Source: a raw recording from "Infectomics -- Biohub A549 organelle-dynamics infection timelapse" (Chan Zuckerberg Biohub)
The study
Live A549 human lung adenocarcinoma cells carrying fluorescent reporters are imaged in 3D over time on a combined label-free and light-sheet microscope. With this marker the archive holds 45 fields with Zika virus at MOI 5 and 9 uninfected control fields.

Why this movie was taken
It is one field (well B3, Zika virus, MOI 5) of a collection made to follow organelles during infection; it was not chosen for what it shows and may be uneventful. Left panel: green = SEC61B (endoplasmic reticulum), magenta = pAL17 (viral infection reporter). The record does not explain pAL17; from general knowledge, such flavivirus sensors are ER-anchored and move to the nucleus when the viral protease cuts them. Right panel: label-free phase of the same field, one plane. 57 frames, 30 min apart, 5 h to 33 h after infection; 0.260 µm per pixel. Nine frames are empty in the archive and shown black. Fluorescence is a projection that may not span the whole cell depth, with gamma 0.7 and fixed contrast; bright parts can saturate. Bleaching, drift and focus are uncorrected.

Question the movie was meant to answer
Do the ER marker, the infection reporter and cell shape change over these hours, and if so when and in which cells?

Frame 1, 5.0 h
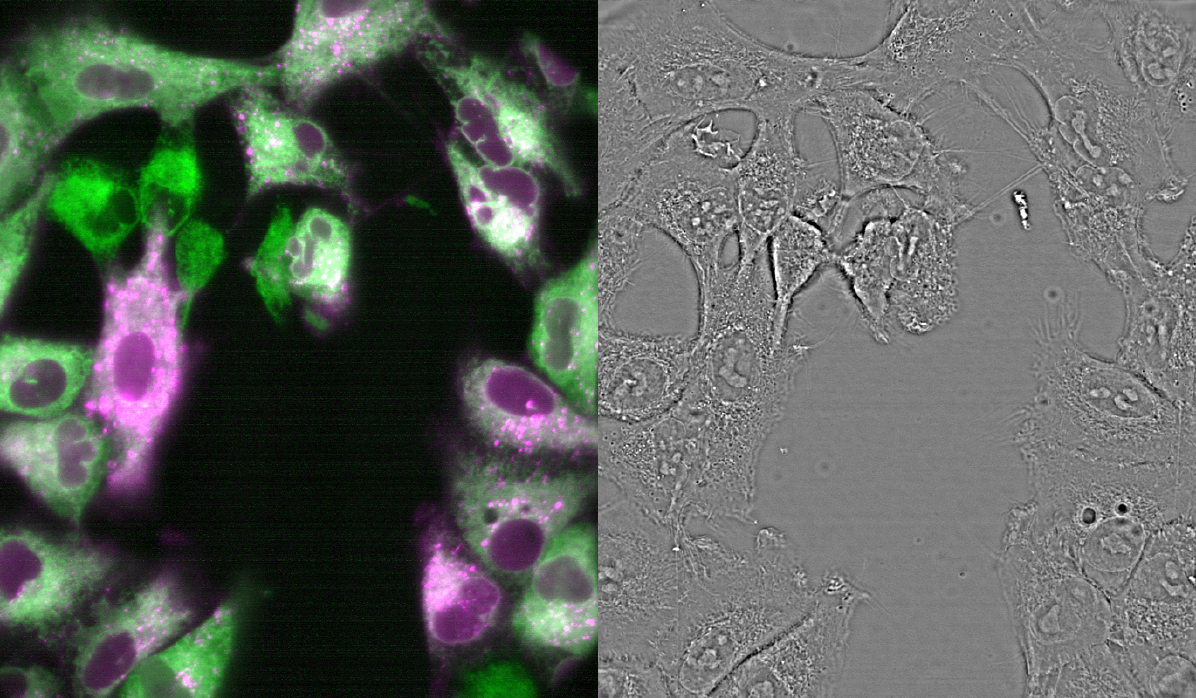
These A549 cells, an airway epithelial line, form a loose sheet around a cell-free gap, with thin protrusions or retraction fibres at its edge. SEC61B, a subunit of the ER's protein-translocation channel, marks the membrane where secretory and membrane proteins are made; here it fills the cytoplasm, densest beside the nucleus, and outlines the nuclear envelope, which is continuous with the ER.

Zika uses this same membrane. From other work, its RNA is translated there into a polyprotein that the viral NS2B-3 protease helps cut, and the ER is remodelled into replication compartments. If pAL17 is an ER-anchored protease sensor, cutting should shift its signal from cytoplasm to nucleus, so the movie tests when, and in which cells, that happens and whether ER or shape changes follow.

At 5 h, most cells are spread with intact nuclei and nucleoli. pAL17 lies mainly in the cytoplasm, including bright puncta, possibly lysosomes or aggregates. Many nuclei already carry some signal, more than their SEC61B-poor interior would suggest; this is probably baseline leakage, though early cleavage cannot be excluded. Expression varies: several compact cells near the gap have strong SEC61B but little pAL17, so they could be infected without reporting it. Some nuclei are deeply lobed, and a few cells look contracted, but one frame cannot tie this to virus.

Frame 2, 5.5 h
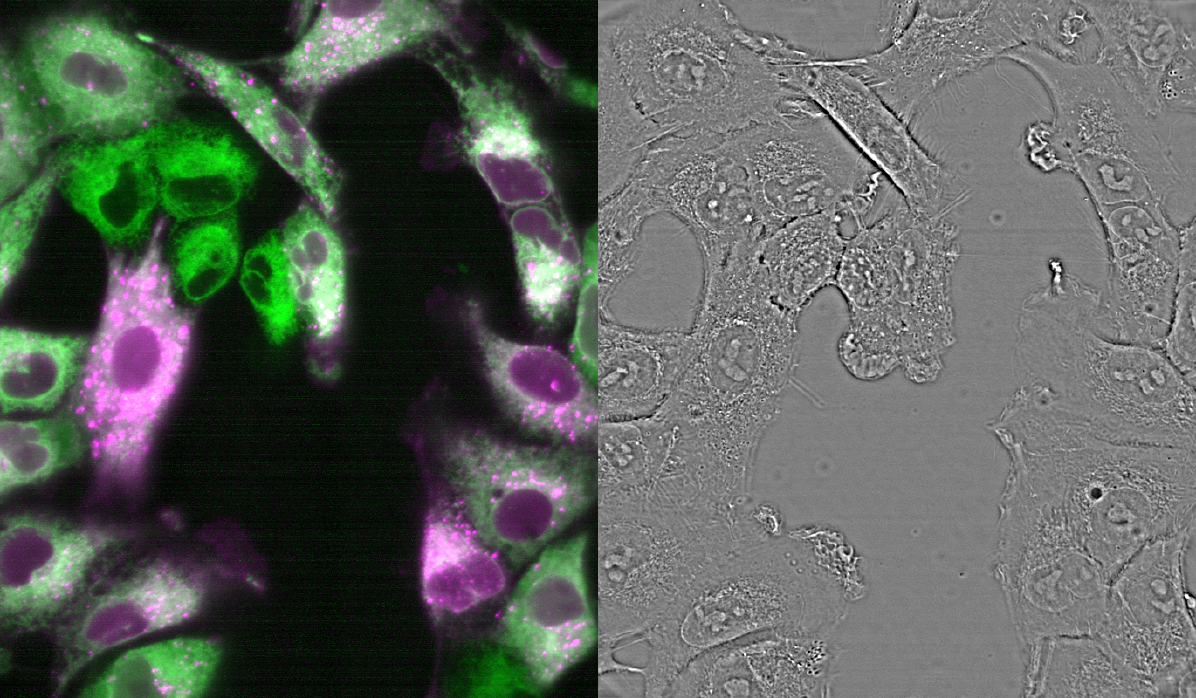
The cells are mostly remodelling and moving, with no clear sign of a viral response yet. The compact, SEC61B-rich cells beside the gap have flattened: their ER has opened into a broader meshwork around nuclei that are now clearly visible, and their dark, rounded-up edges in phase have softened. Their contraction was therefore reversible, which argues against early death. A neighbour, probably the polygonal cell just above them, has drawn out into a narrow spindle, while other cells push ruffled lamellae into the gap. This probably reflects actin-driven protrusion and changing adhesion at a free edge. Lobed nuclei changed outline too, suggesting they deform with the cell.

pAL17 shows no consistent move into nuclei; the strongly SEC61B-positive cells still have little of it. Faint pAL17 does extend into thin lamellae with almost no SEC61B, so some reporter is probably cytosolic or at the plasma membrane. An uncleaved or leaky free pool would also fit the early nuclear signal, making nuclear pAL17 alone weak evidence of protease activity.

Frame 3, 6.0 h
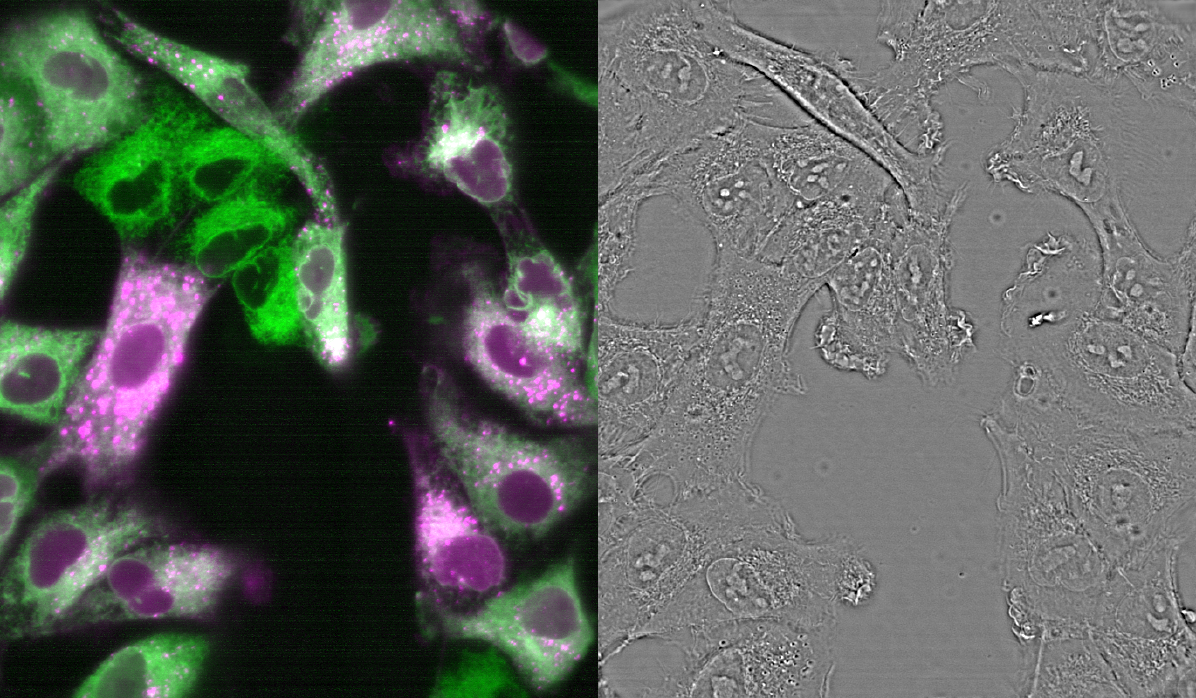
The cells are still mainly migrating, and the clearest event is two neighbours on the far side of the gap pulling apart. At 5.5 h their nuclei lay side by side with the dense SEC61B regions facing away from each other. Now the cells are joined only by a thin strand, each having moved toward its own ER-rich side with the nucleus trailing. That mirror-image layout would fit sister cells from a recent division, but the division was not seen, and contact-driven repolarisation would look similar. The upper cell's ER spreads forward in fine strands, probably along microtubules. The lower cell's nucleus has crumpled, with a small lobe ringed by SEC61B beside it, which supports mechanical deformation, though fragmentation cannot be excluded.

The SEC61B-rich group keeps flattening, and the spindle cell has thinned and lengthened alongside it. pAL17 still shows no consistent shift into nuclei: those already positive remain so, and the SEC61B-rich cells remain nearly negative. Nothing here yet points to viral protease activity.

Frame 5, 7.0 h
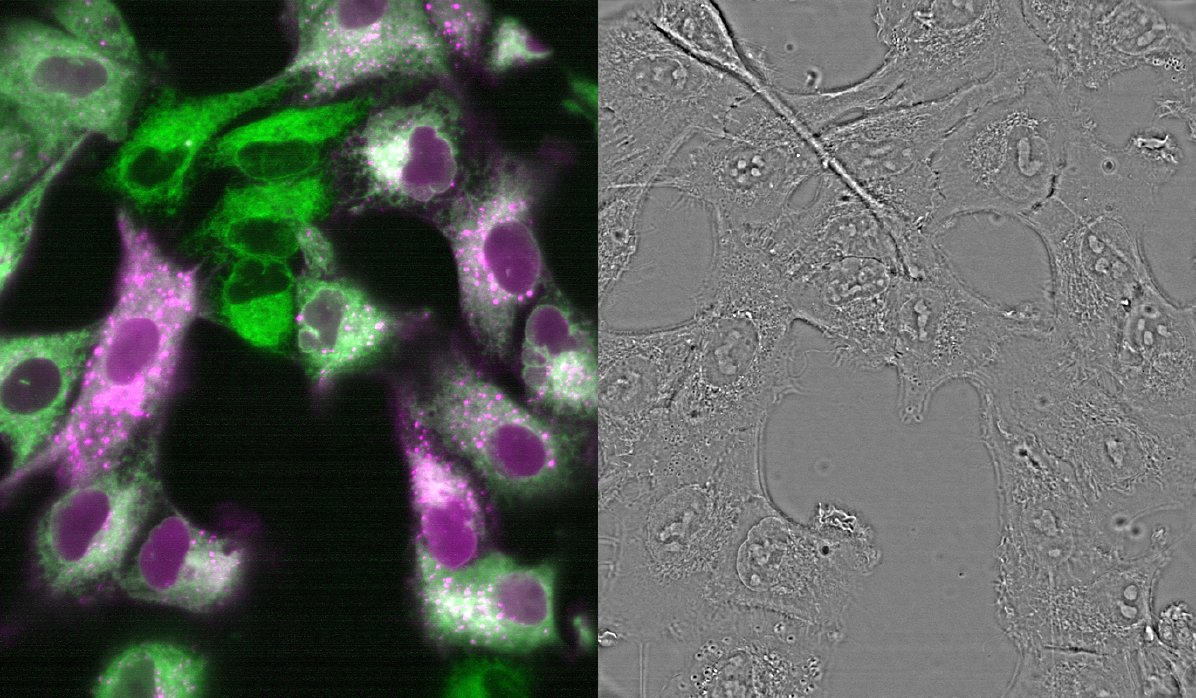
The cells have begun closing the gap: lamellae from its two sides met between 6.0 and 7.0 h, leaving a small oval opening with smooth, curved edges and a larger space below. The SEC61B-rich cells stretched toward the opposite side, where the upper migrating cell turned back and spread its ER as an open mesh. The smooth edges suggest tension, probably actomyosin. Meanwhile the spindle cell's body retreated, leaving a long tether whose anchored tip still holds ER strands.

The separated neighbours did not simply continue apart: an oval-nucleus cell moved in between while the lower cell shifted away. That cell's small SEC61B-ringed compartments persist, so stable lobes or micronuclei now look likelier than brief crumpling. By contrast, a bilobed nucleus at the lower edge became a smooth oval, showing that some lobing is reversible.

pAL17 puncta redistributed, but nuclear signal shows no consistent gain and the SEC61B-rich cells remain nearly negative. Vigorous spreading still gives no sign of viral damage.

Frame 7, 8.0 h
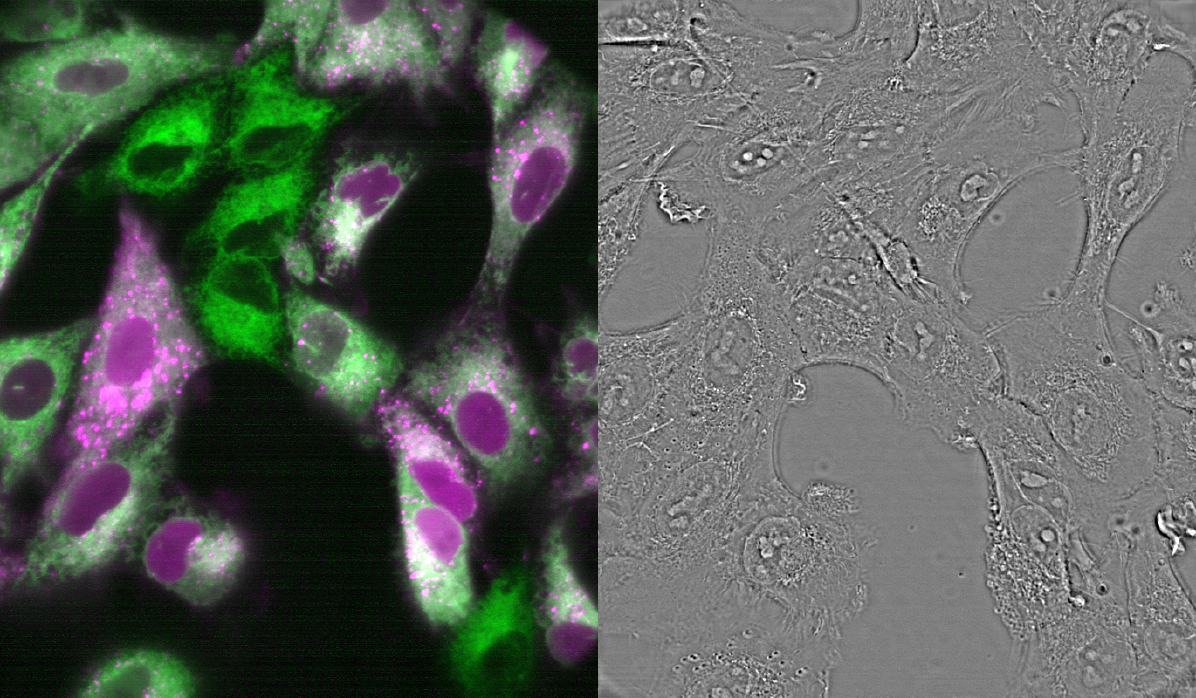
The spindle cell's trailing tether appears to have snapped. It thinned by 7.5 h, and by 8.0 h its long middle was gone, leaving a short spindle-shaped fragment on the sheet that still holds SEC61B-positive ER. Probably the cell body kept pulling while the tip stayed adhered, so cytoplasm was torn off; a thread lifted out of the phase plane would look similar.

Bridging of the gap is now involving whole cell bodies. The mixed-reporter cell at the gap edge stretched across to its opposite neighbours, and its lobed nucleus became a smooth oval, again showing reversible deformation. Meanwhile the oval-nucleus cell moved away and drew out a tapering tail, enlarging the small opening. The upper migrating cell swung its dense ER toward the SEC61B-rich group, as an envelope-lined cleft opened in its nucleus and then changed shape.

pAL17 puncta coarsened in its brightest cell. The first faint rise in nuclear pAL17 may be starting: between 7.0 and 8.0 h, five of eight followed nuclei brightened by roughly 15-45%, while the mixed-reporter and oval-nucleus cells did not. So small a step could still come from nuclei changing thickness, so protease activity is hinted at, not shown.

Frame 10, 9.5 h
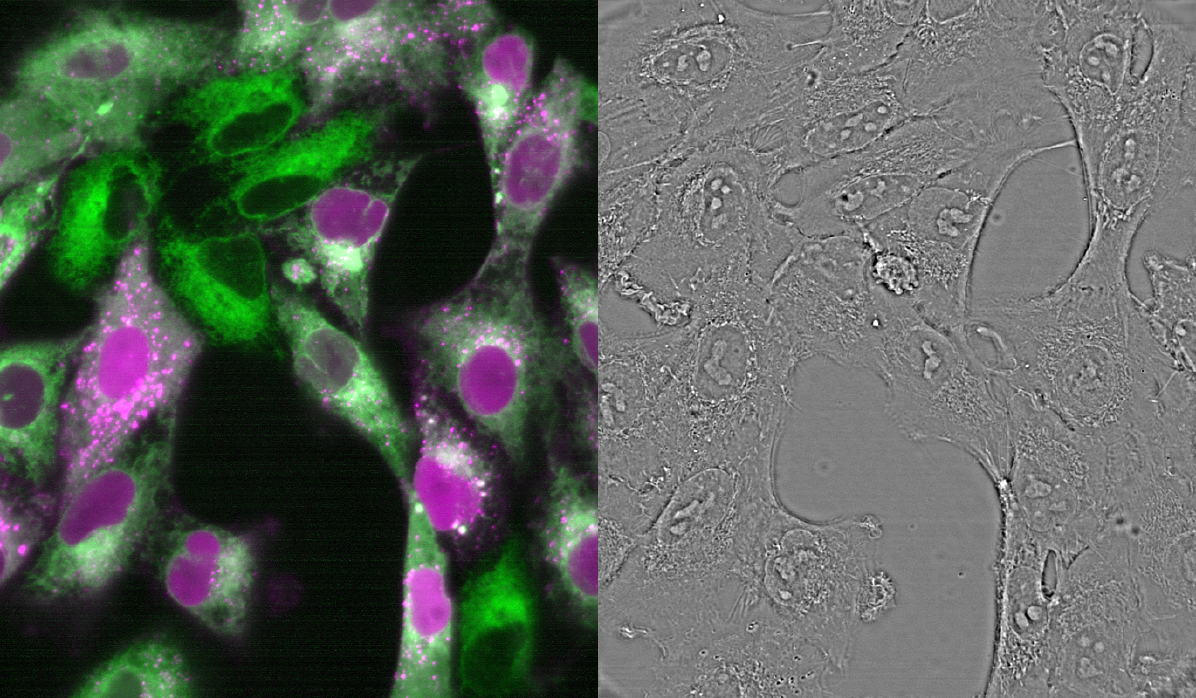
Nuclear pAL17 is now rising across much of the sheet. Seven of nine nuclei followed since 8.0 h are brighter, by about 10-55%, while the mixed-reporter cell and a large spread cell are nearly unchanged. The typical nuclear signal has just overtaken that of the surrounding cytoplasm, whereas nuclei in uninfected fields stay at about two-thirds of it. That supports viral cleavage; a similar ER-anchored sensor began to enter nuclei about 8 h after dengue infection (PMC9640912). The most striking pair are two overlapping cells at the gap edge, which slid apart between 8.5 and 9.5 h, the lower thinning into a spindle. Spreading or nuclear thickness could exaggerate their gain, but not one shared by so many cells. New puncta in the upper cell carry both SEC61B and pAL17, possibly ER-derived material entering autophagy or aggregates.

The mixed-reporter cell reached the spindle's tip, and together they form a smooth, concave edge, probably under actomyosin tension. The SEC61B-rich group loosened as one member moved into the neighbouring space; these cells remain nearly pAL17-negative.

The detached tether fragment rounded into a rough ball that still holds ER, strengthening the case that it was torn off. A nucleus beside the gap became bilobed again, without evidence of fragmentation.

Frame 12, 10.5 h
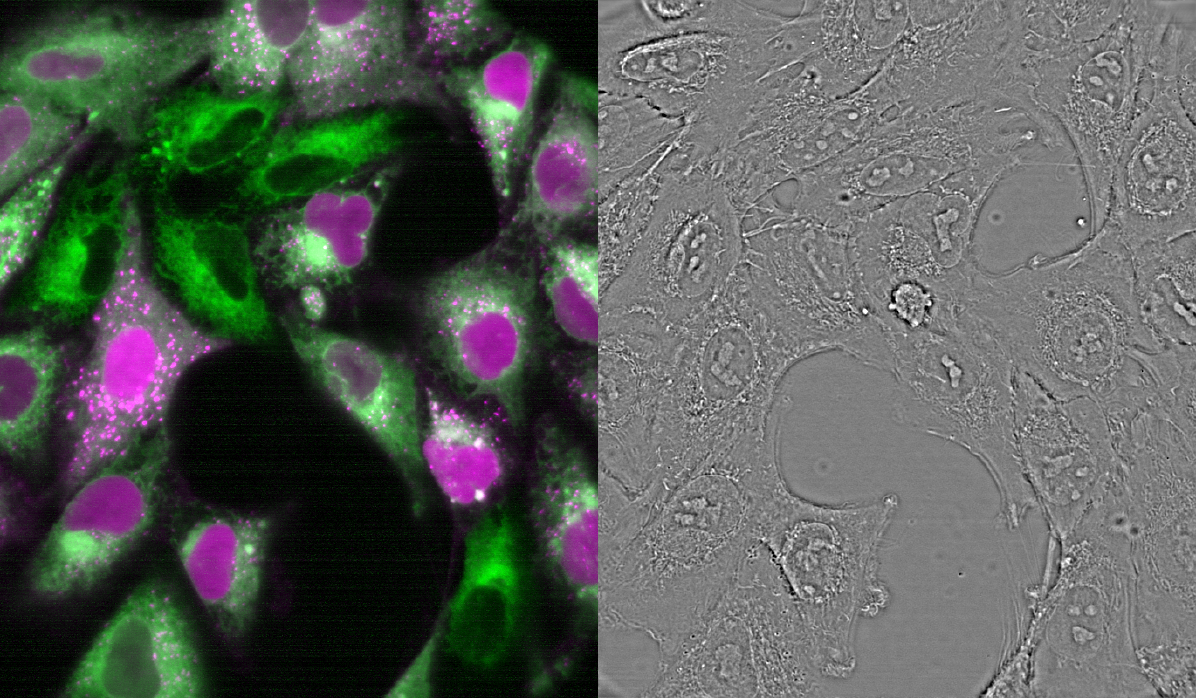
The nuclear pAL17 rise is persisting and spreading, as expected if the viral protease is cutting its ER anchor in many cells. Nuclei are now typically about one and a half times as bright as their cytoplasm, and about half exceed that, while the cytoplasm grows dimmer; in uninfected fields no measured nucleus reaches this. The brightest-puncta cell, the bilobed cell and the small cell with dense ER near the upper edge changed most, while the mixed-reporter cell lags. The upper of the two overlapping cells keeps a strong nucleus as it turns from smooth to lobed, so the signal is not a passing thickness effect. The lower one, the spindle, migrated out of view by 10.5 h.

Its departure pulled the pair apart, leaving a thin pAL17-positive strand, poor in SEC61B, that is probably a retraction fibre. The mixed-reporter cell's tail now ends freely. Bodies carrying both SEC61B and pAL17 persist against the upper cell's nucleus, fitting ER-derived aggregates or autophagic bodies.

The SEC61B-rich cells spread their ER into a looser mesh, and one gained bright SEC61B foci, yet they remain nearly pAL17-negative. One nucleus beside the small opening became more deeply lobed while the lower bilobed nucleus smoothed again. Lobed nuclei also occur in uninfected fields, so lobing alone does not report infection.

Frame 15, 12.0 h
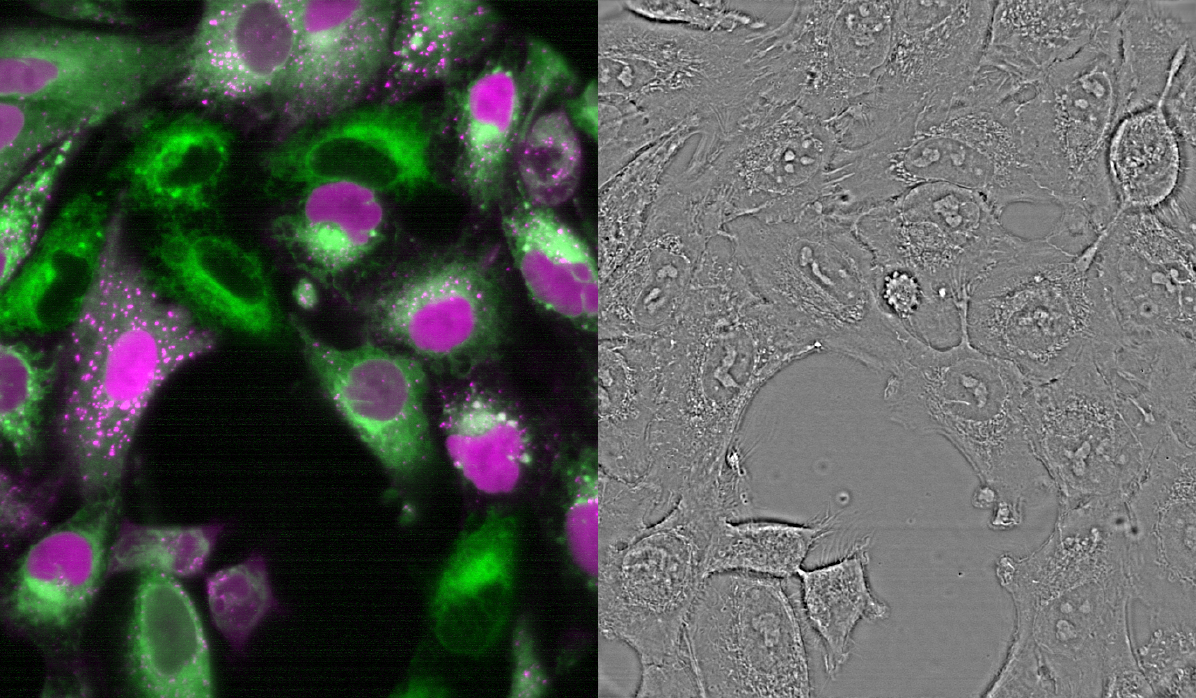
The sheet is still proliferating: a cell on the lower edge of the large gap divided. Still spread at 11.0 h, it had rounded into a teardrop held by a retraction fibre by 11.5 h. By 12.0 h, two small daughters lay side by side and were already respreading. A second cell, on the far side of the small opening, rounded up by 12.0 h, probably entering mitosis. Its nuclear pAL17 gave way to a diffuse signal around a dark, irregular centre, as expected if envelope breakdown releases a soluble nuclear pool that condensed chromosomes exclude. Both daughters look dimmer than their mother's nucleus, through dispersal or because rounded cells exceed the projected depth.

Mitosis can therefore reset nuclear pAL17 without any change in protease activity, and later re-accumulation in these cells would not by itself show cleavage.

Elsewhere, lamellae nearly closed the small opening, and the upper cell's lobed nucleus became compact but still notched. The SEC61B-rich cells remain nearly pAL17-negative. Division shows these cells are viable, not that they are uninfected.

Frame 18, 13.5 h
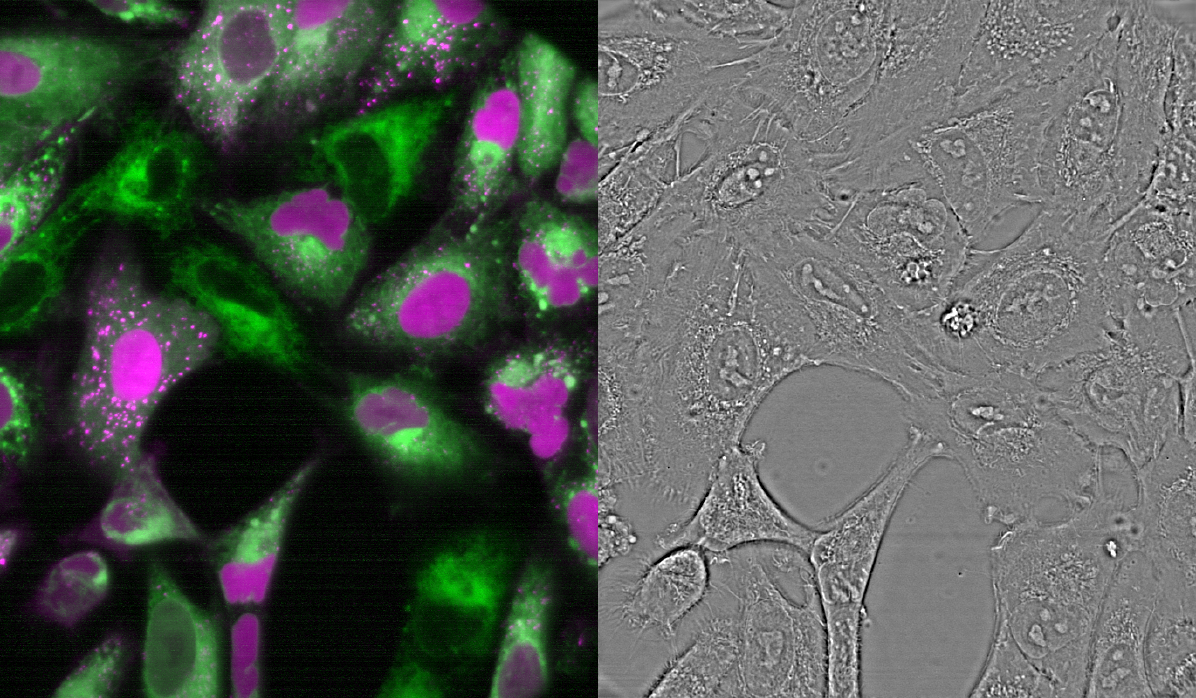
Mitosis now accounts for the fastest pAL17 changes. The daughters at the gap edge regained bright nuclei by 12.5 h, within half an hour of looking dim, which fits a soluble pool re-imported as envelopes reformed. Whether that pool was already cleaved remains unknown. Their nuclei face each other with ER on the outer sides, making sisterhood likelier for the mirror-image pair at 6.0 h. The daughters then stretched across the gap. The rounded cell beyond the small opening became two linked cells by 12.5 h. A third cell, beside the first daughters, lost its bright nuclear signal by 13.0 h and appears as two dim-nucleus cells at 13.5 h.

Without dividing, the mixed-reporter cell gathered its ER into a dense patch indenting its nucleus, while two neighbours became deeply multilobed. ER crowding, possibly viral remodelling, or ordinary centrosome-centred reorganisation could cause this.

The torn-off fragment lost its SEC61B signal by 12.5 h as phase showed a vesicle cluster, probably its breakup. The SEC61B-rich cells remain nearly pAL17-negative.

